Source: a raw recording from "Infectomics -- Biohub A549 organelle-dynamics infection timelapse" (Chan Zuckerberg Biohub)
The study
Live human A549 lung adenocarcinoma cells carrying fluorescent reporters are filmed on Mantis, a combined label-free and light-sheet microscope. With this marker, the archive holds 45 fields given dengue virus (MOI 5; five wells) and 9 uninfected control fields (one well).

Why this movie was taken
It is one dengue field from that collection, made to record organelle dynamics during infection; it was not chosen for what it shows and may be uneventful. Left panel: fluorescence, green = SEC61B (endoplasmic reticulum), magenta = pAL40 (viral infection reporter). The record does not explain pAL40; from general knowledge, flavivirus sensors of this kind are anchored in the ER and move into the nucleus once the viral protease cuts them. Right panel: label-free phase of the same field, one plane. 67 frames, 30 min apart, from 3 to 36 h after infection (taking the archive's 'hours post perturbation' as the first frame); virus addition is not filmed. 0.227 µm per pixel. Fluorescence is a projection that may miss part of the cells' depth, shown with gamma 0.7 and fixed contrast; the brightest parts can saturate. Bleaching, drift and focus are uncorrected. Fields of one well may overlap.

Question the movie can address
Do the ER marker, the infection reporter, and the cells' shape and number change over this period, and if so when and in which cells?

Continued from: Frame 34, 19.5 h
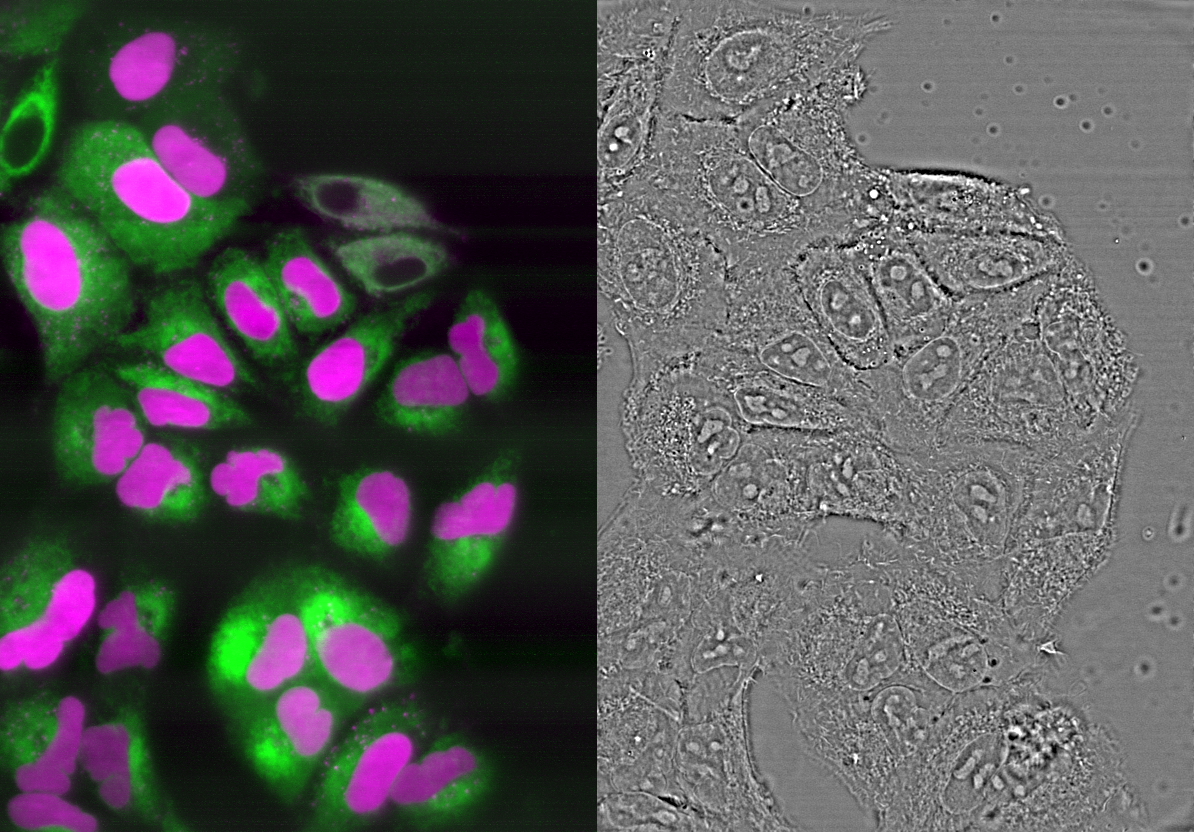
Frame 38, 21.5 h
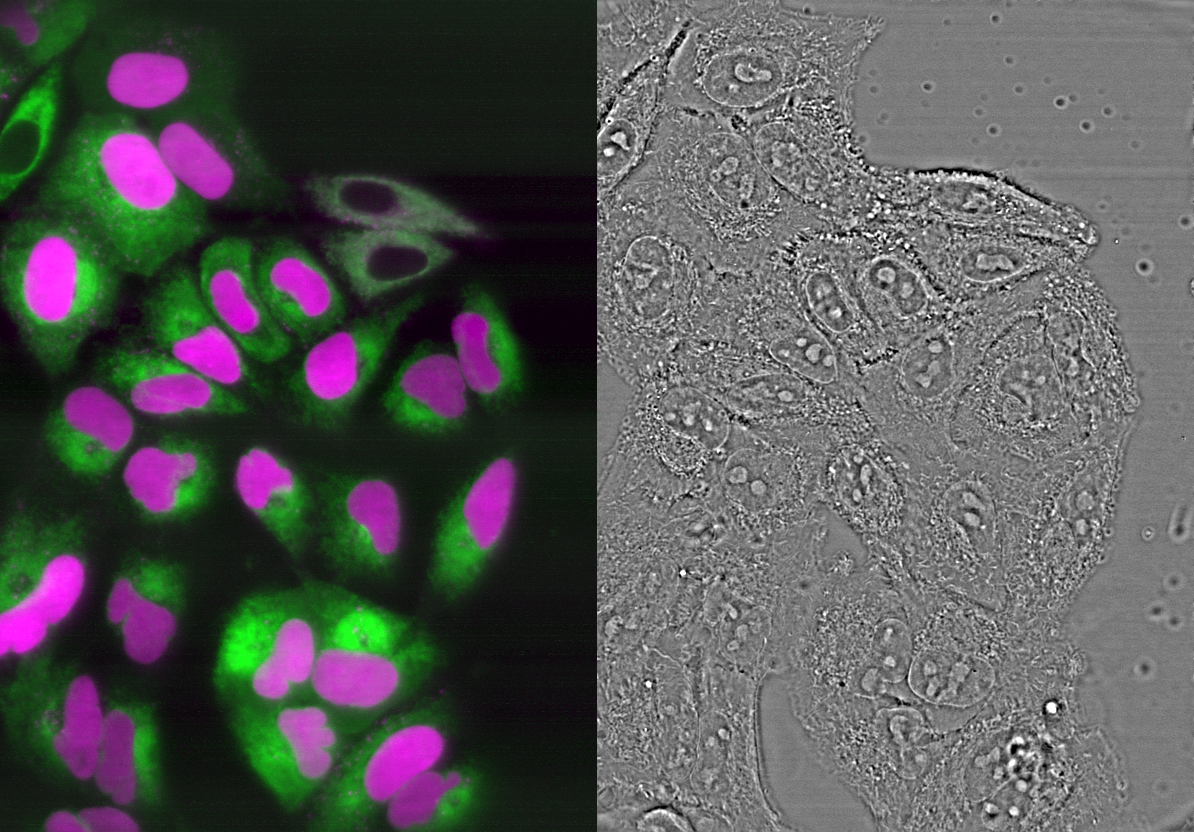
No cell in full view divides or newly activates its sensor over these two hours. The infected-looking cells instead keep reshaping nuclei around dense ER. In the lower group, one nucleus from the 17.5 h division goes from bean-shaped to two-lobed by 21 h, well after mitosis. The undivided neighbour's rounded nucleus flattens beneath its SEC61B mass over the same period, so mitotic exit cannot be the whole cause. Pressure from virus-remodelled ER is plausible, but cytoskeletal forces or crowding could also act. The deformation remains reversible: one left-hand lobed nucleus smooths by 20.5 h although ER still lies beside it.

The two outer-edge cells, which divided at 8 h, keep smooth nuclei that exclude pAL40 and a fairly even ER. Uninfected fields refine this comparison: some nuclei there are notched or lobed too, often beside bright perinuclear ER, so deformation is not specific to sensor-positive cells. ER clumping is more telling, because it rises in this field and in a dengue field from another well but not in the two uninfected fields. In other cells, Zika and dengue gather ER into compact perinuclear replication compartments (PMC10754076), which these masses could be.

The corpse becomes more compact with refractile bodies while nearby nuclei stay intact, so death is not spreading yet.

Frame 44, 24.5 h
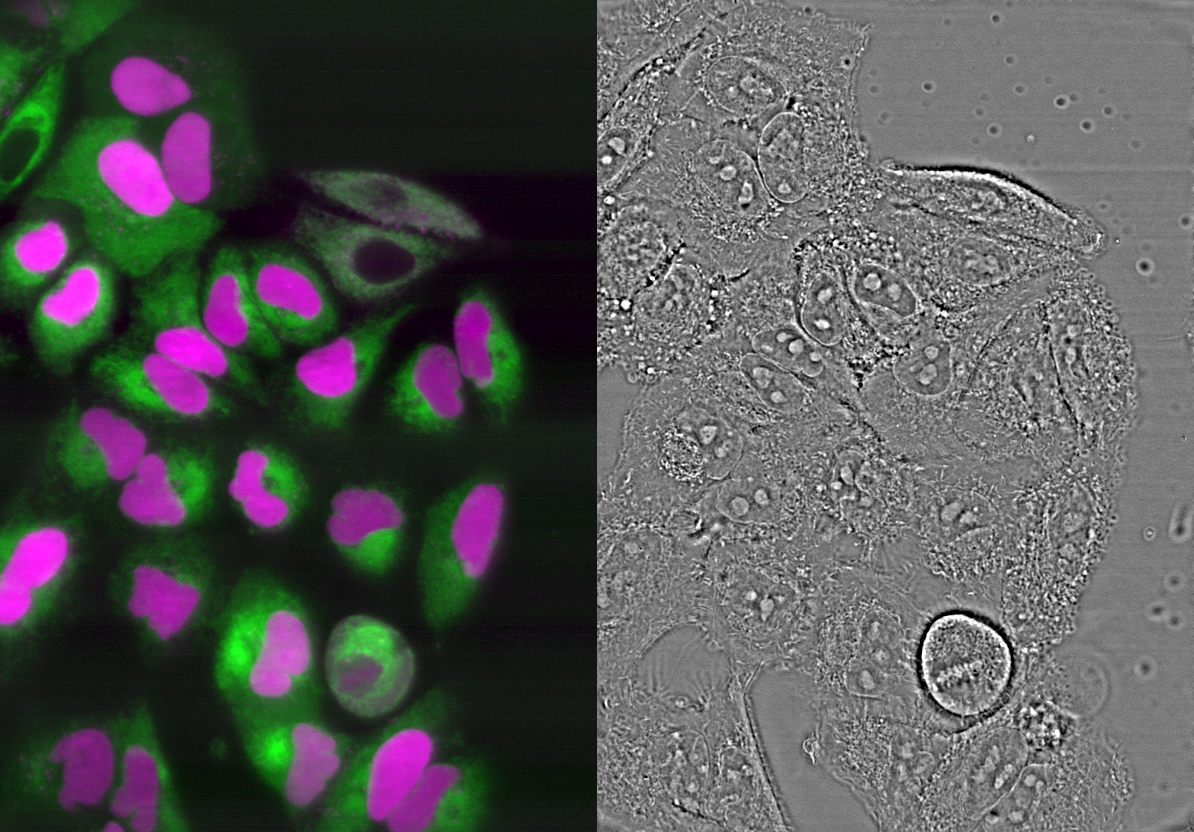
Sensor-positive cells resume dividing after the quiet two hours, so active pAL40 still does not mean arrest. The large cell at the left edge rounds at 23.5 h, splits by 24 h, and both daughters have concentrated pAL40 in their nuclei by 24.5 h. The lower group's previously undivided cell enters mitosis next: at 24 h pAL40 spills from its nucleus while phase still shows it spread, probably as the nuclear envelope becomes permeable, and by 24.5 h it is round with a metaphase-like plate. Its dense SEC61B mass has become a broader zone around the chromosomes, so the condensed ER did not block mitotic entry.

A sensor-positive cell at the island's left vacuolates briefly. Large phase-dark vacuoles surround its compact ER mass at 23.5 h, shrink by 24 h and are gone by 24.5 h, so the fluid was taken in and cleared within about an hour.

In undivided cells of the central group, one nucleus curves into a C around its SEC61B mass and its right-hand neighbour indents as ER compacts against it, again uncoupling deformation from recent mitosis.

The lower outer-edge cell still sharply excludes pAL40. Its upper sister's nucleus blurs as the cell thickens at its margin, so overlying cytoplasm is likelier than import. No further cell visibly dies.

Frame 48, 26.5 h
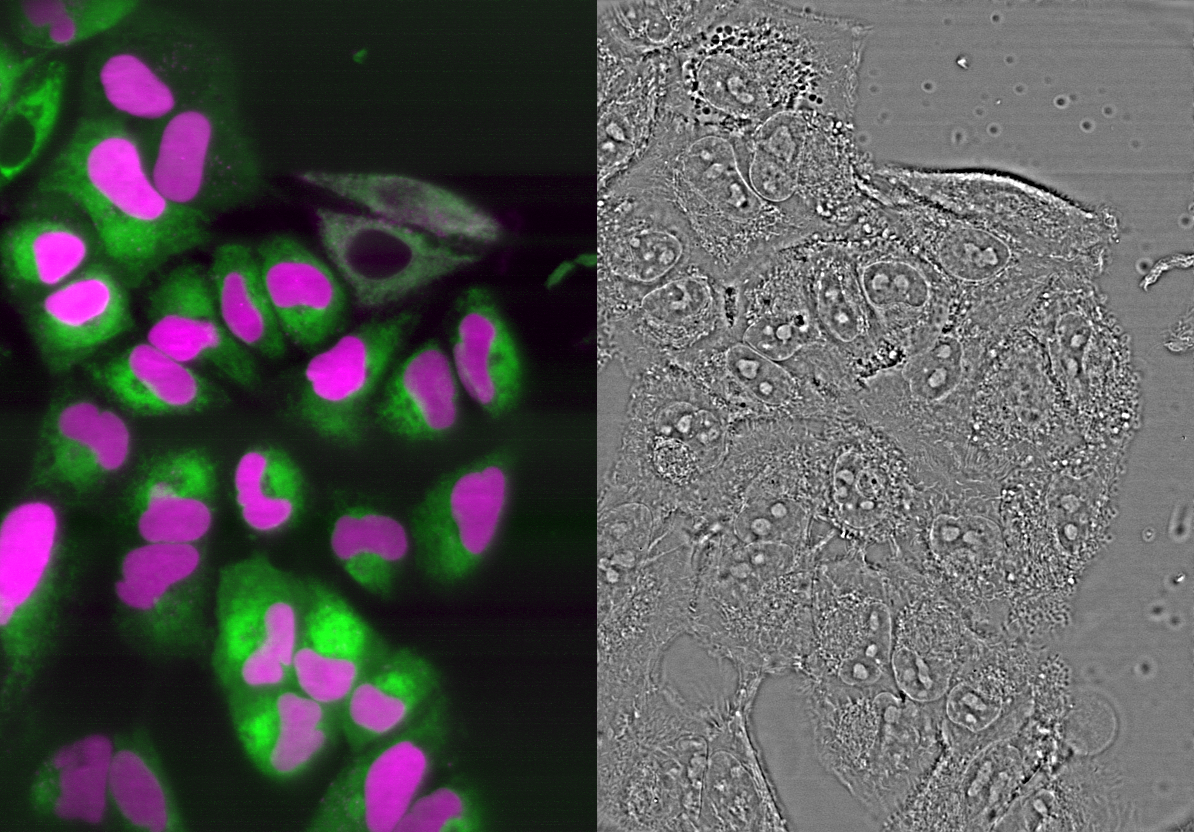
The lower group's mitotic cell completes division and rapidly rebuilds the polarised ER seen before mitosis. At 25 h it is two daughters with pAL40 already concentrated in their nuclei; by 25.5 h SEC61B is densely packed on one side of each nucleus, most strikingly in the left daughter, whose nucleus flattens against it. The ER arrangement thus survives division or quickly re-forms, perhaps through centrosome-based organisation or inherited virus-remodelled membrane.

In an undivided cell of the central group, SEC61B presses into a nuclear cleft as one lobe shrinks and dims, again linking deformation to dense ER.

Fluid-filled vacuoles, seen earlier in single cells, now appear in more of them. Phase-dark bodies, opposite in contrast to dense nucleoli, form in one island cell from 25 h and mostly clear by 26.5 h, leaving a few beside its nucleus; by then many surround the top cell's nucleus. Macropinosomes or swollen endosomes are likely; infection or stress could contribute. No such vacuole rings appeared in the two uninfected fields compared.

Both outer-edge nuclei clearly exclude pAL40 at 25-26 h, supporting the overlying-cytoplasm reading of the earlier blur.

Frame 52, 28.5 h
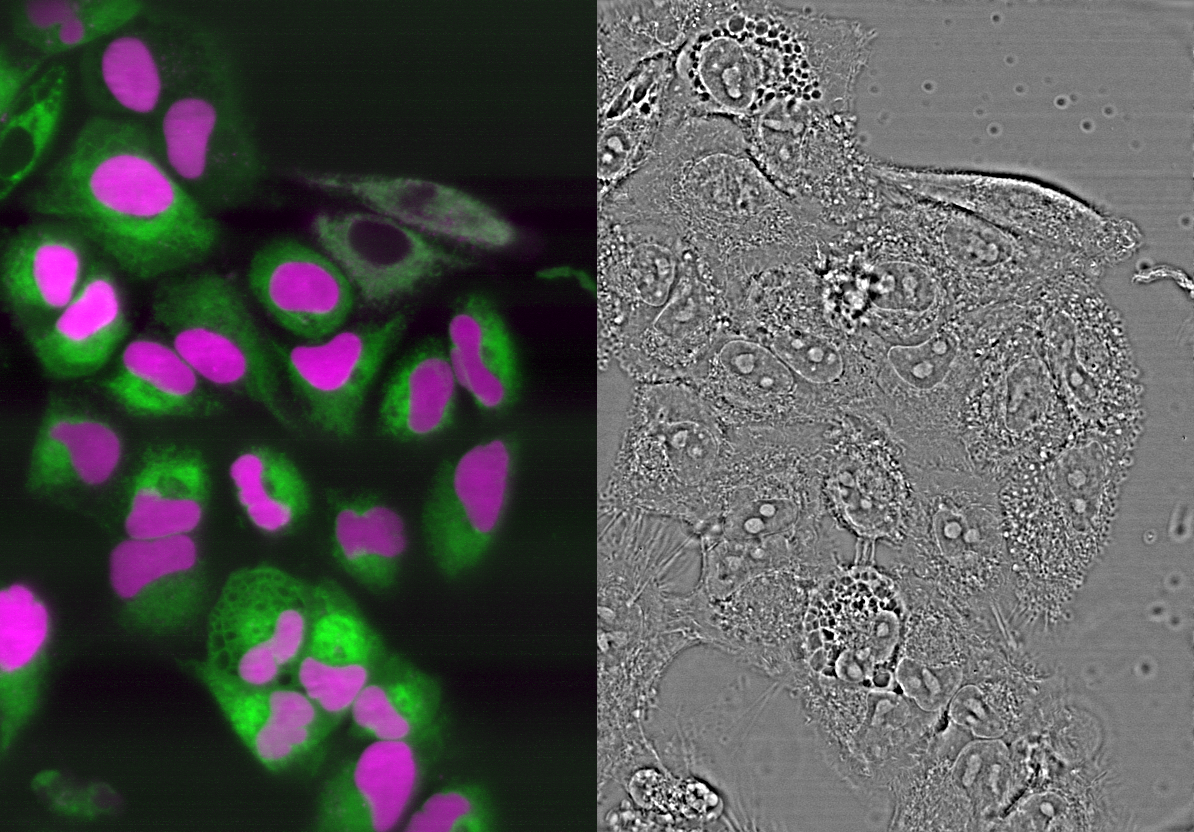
Death now becomes a recurring outcome among sensor-positive cells. In the middle island, a cell whose narrow pAL40-filled nucleus is intact at 27 h is a granular, blebbed corpse by 27.5 h. In the lower left corner, one cell has collapsed by 27 h, and the other loses its nuclear signal by 27.5 h. Such rapid blebbing suggests apoptosis. It is probably infection-related: two uninfected fields followed for the same 36 h under the same imaging showed no blebbed corpses, so light alone is an unlikely cause. The nuclei flanking the island corpse smooth out by 28 h, so crowding probably contributed to their deformation.

A slower change affects the lower group's upper left cell. Small vacuoles appear from 27 h and enlarge until, at 28.5 h, SEC61B lines them as a honeycomb and its dense mass has dispersed. They may be swollen ER, or endosomes with ER squeezed between them. Vacuoles also persist in the top cell. They appear too in the SEC61B-rich upper left cell, whose nucleus stays dark, so vacuolation does not require visible sensor activation.

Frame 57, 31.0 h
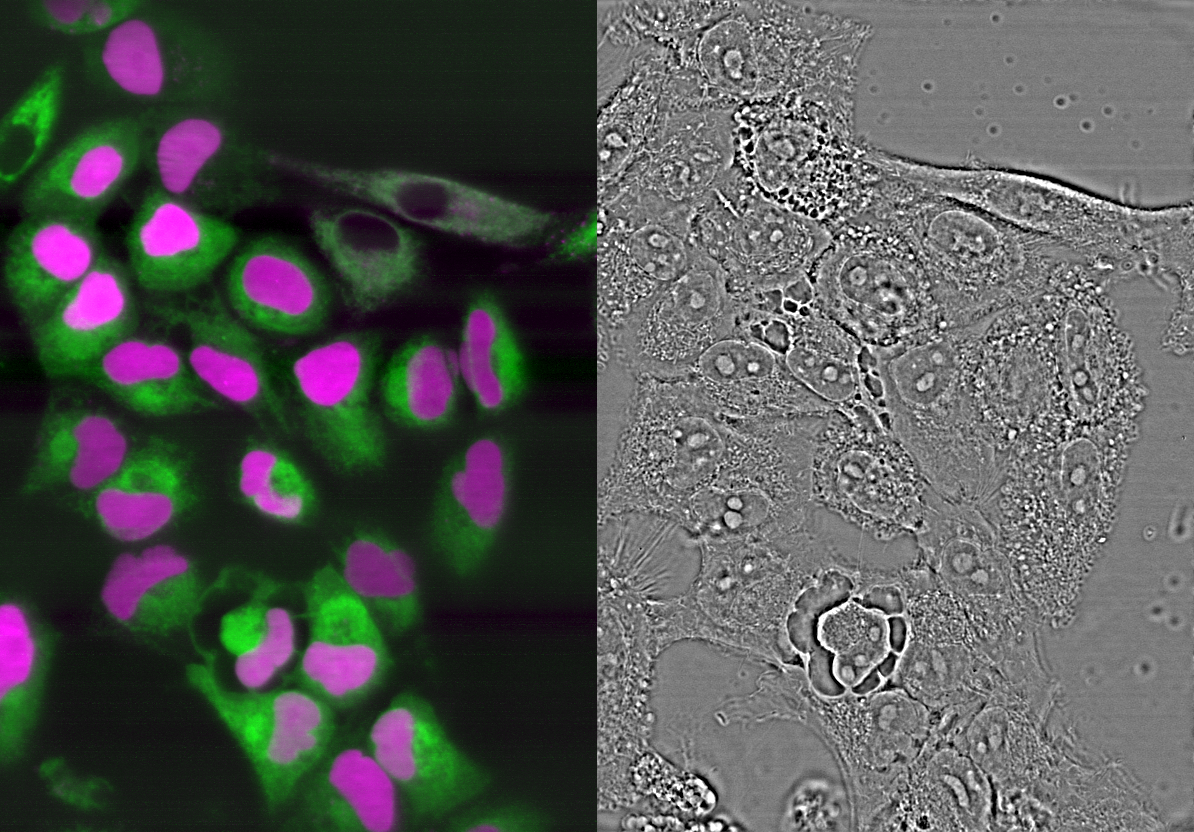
Sensor-positive cells still divide 26-28 h into the recording, even as others vacuolate. The large upper cell rounds at 29 h with pAL40 dispersed, separates into two daughters by 29.5 h, and both nuclei are refilled by 30 h, repeating the fast re-import of probably already cleaved reporter.

In the lower group's vacuolated cell, the honeycomb coarsens as vacuoles probably fuse, until by 31 h a few large ones encircle a compact centre. SEC61B remains as thin strands between them, and its dense mass, dispersed at 28.5 h, re-forms beside the nucleus by 30 h. The nucleus keeps its pAL40, so the cell has not visibly died. Swollen ER or fused endosomes both remain possible. Elsewhere vacuolation is reversible: the top cell's vacuoles largely clear by 29.5 h, while its neighbour's multiply from 30.5 h.

The island corpse breaks up by 29.5 h, leaving dense bodies over the adjacent living cell, perhaps engulfed remains. Both outer-edge nuclei still exclude pAL40.

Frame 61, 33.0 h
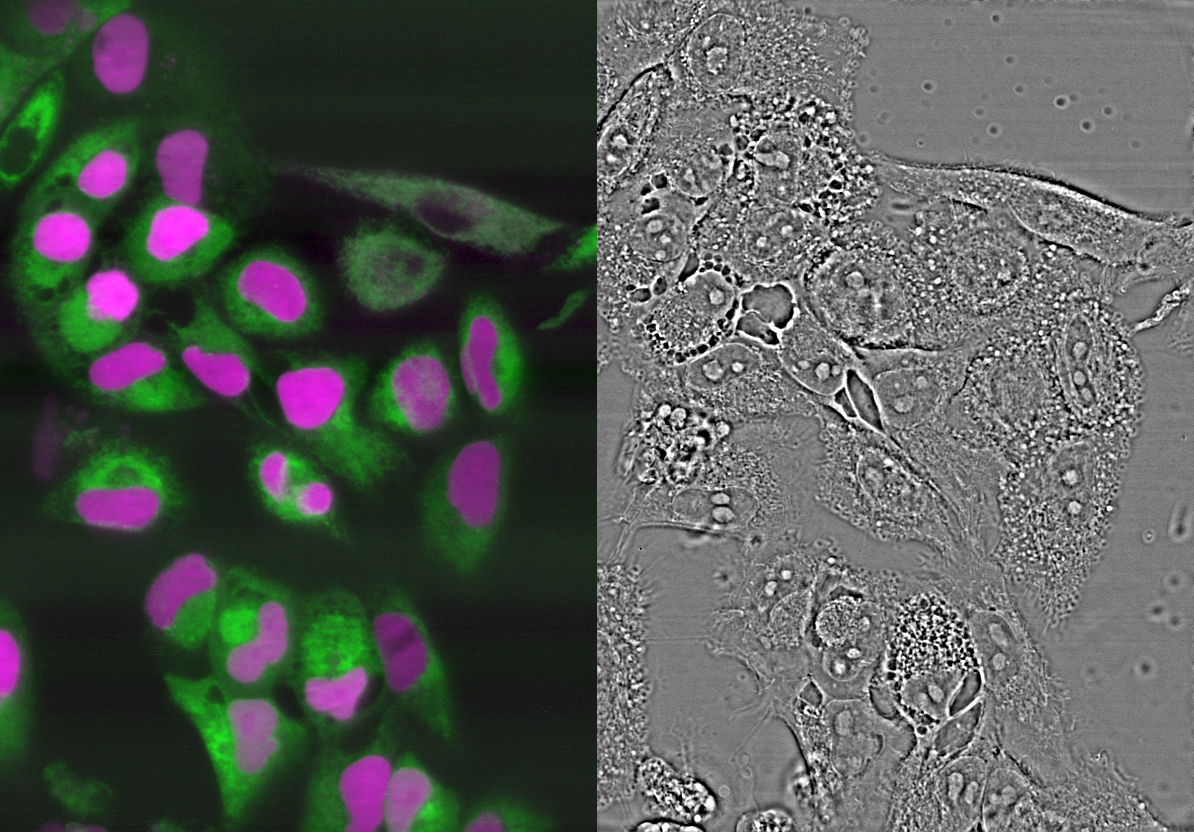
Vacuolation and death take different courses in neighbouring cells. The lower group's most vacuolated cell recovers its shape: its giant vacuoles shrink to a crescent by 32.5 h and are nearly gone by 33 h, while its SEC61B mass and pAL40-filled nucleus persist. Its fluid was probably expelled or resorbed, so even extreme swelling is not a committed death step. Its right-hand neighbour begins the same process at 31.5 h: small vacuoles crowd its cytoplasm and perforate its dense SEC61B, and its nucleus flattens below. More vacuoles ring a left-hand island cell from 32 h.

By contrast, a left-hand sensor-positive cell with a nucleus indented by compact ER dies without swelling first. It is intact at 32 h, then a blebbed, granular corpse with faint reporter fragments by 32.5 h, again suggesting apoptosis. This is the cell that vacuolated briefly at 23.5-24 h, so clearing vacuoles did not guarantee survival.

The cell sheet also loosens. Flat gaps that opened around the 27.5 h death from 29.5 h have widened, with thin SEC61B-bearing strands along them, as neighbours retract.

The small central cell's C-shaped nucleus narrows into two lobes without mitotic rounding. The lower outer-edge nucleus blurs from 32 h as SEC61B overlies it, so late pAL40 import remains unproven; its sister still excludes the sensor.

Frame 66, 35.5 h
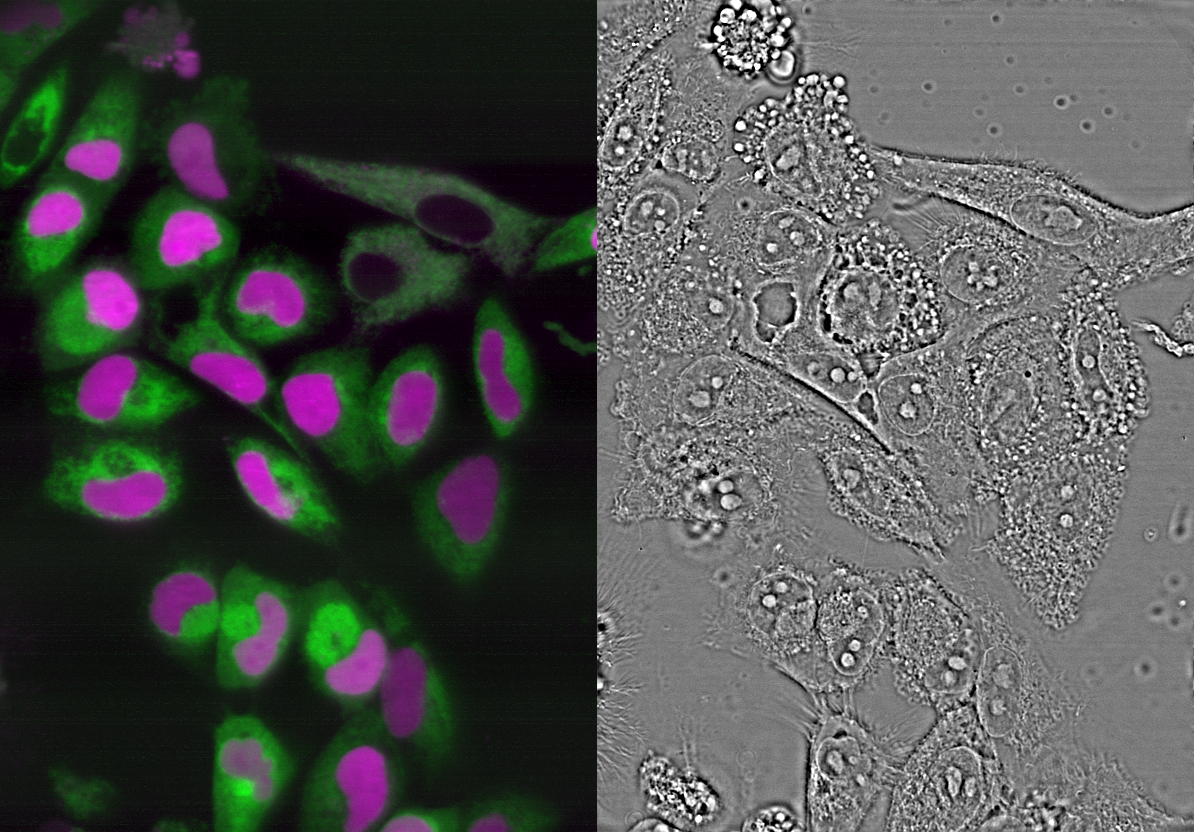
Another sensor-positive cell dies, while strongly vacuolated cells again recover. The top cell, spread with an intact pAL40-filled nucleus at 34 h, has contracted with a shrunken nucleus by 34.5 h and is a blebbed corpse with pAL40 in its fragments by 35 h. Such rapid collapse suggests apoptosis, probably infection-related. No swelling immediately precedes it, but this is the cell ringed by vacuoles from 26.5 to 29 h, so earlier vacuolation may still mark a stressed cell. Its neighbour below, itself vacuolated from about 30 h, retracts and carries rounded peripheral bodies, but its nucleus survives.

In the lower group, the newly vacuolated cell clears most of its vacuoles by 34 h. SEC61B re-forms a dense mass around a dim centre, and the nucleus curves beside it, consistent with ER re-gathering around the centrosome. A central island cell instead accumulates a ring of vacuoles, most clearly from 34 h, and its nucleus becomes notched.

The small central cell's two lobes become one crescent by 35 h, so this was reversible deformation or a changed viewing angle rather than fragmentation. Both outer-edge nuclei sharply exclude pAL40, making the lower cell's blur at 33 h overlying cytoplasm. They thus remain sensor-negative to near the end, though uninfected status is unproven.

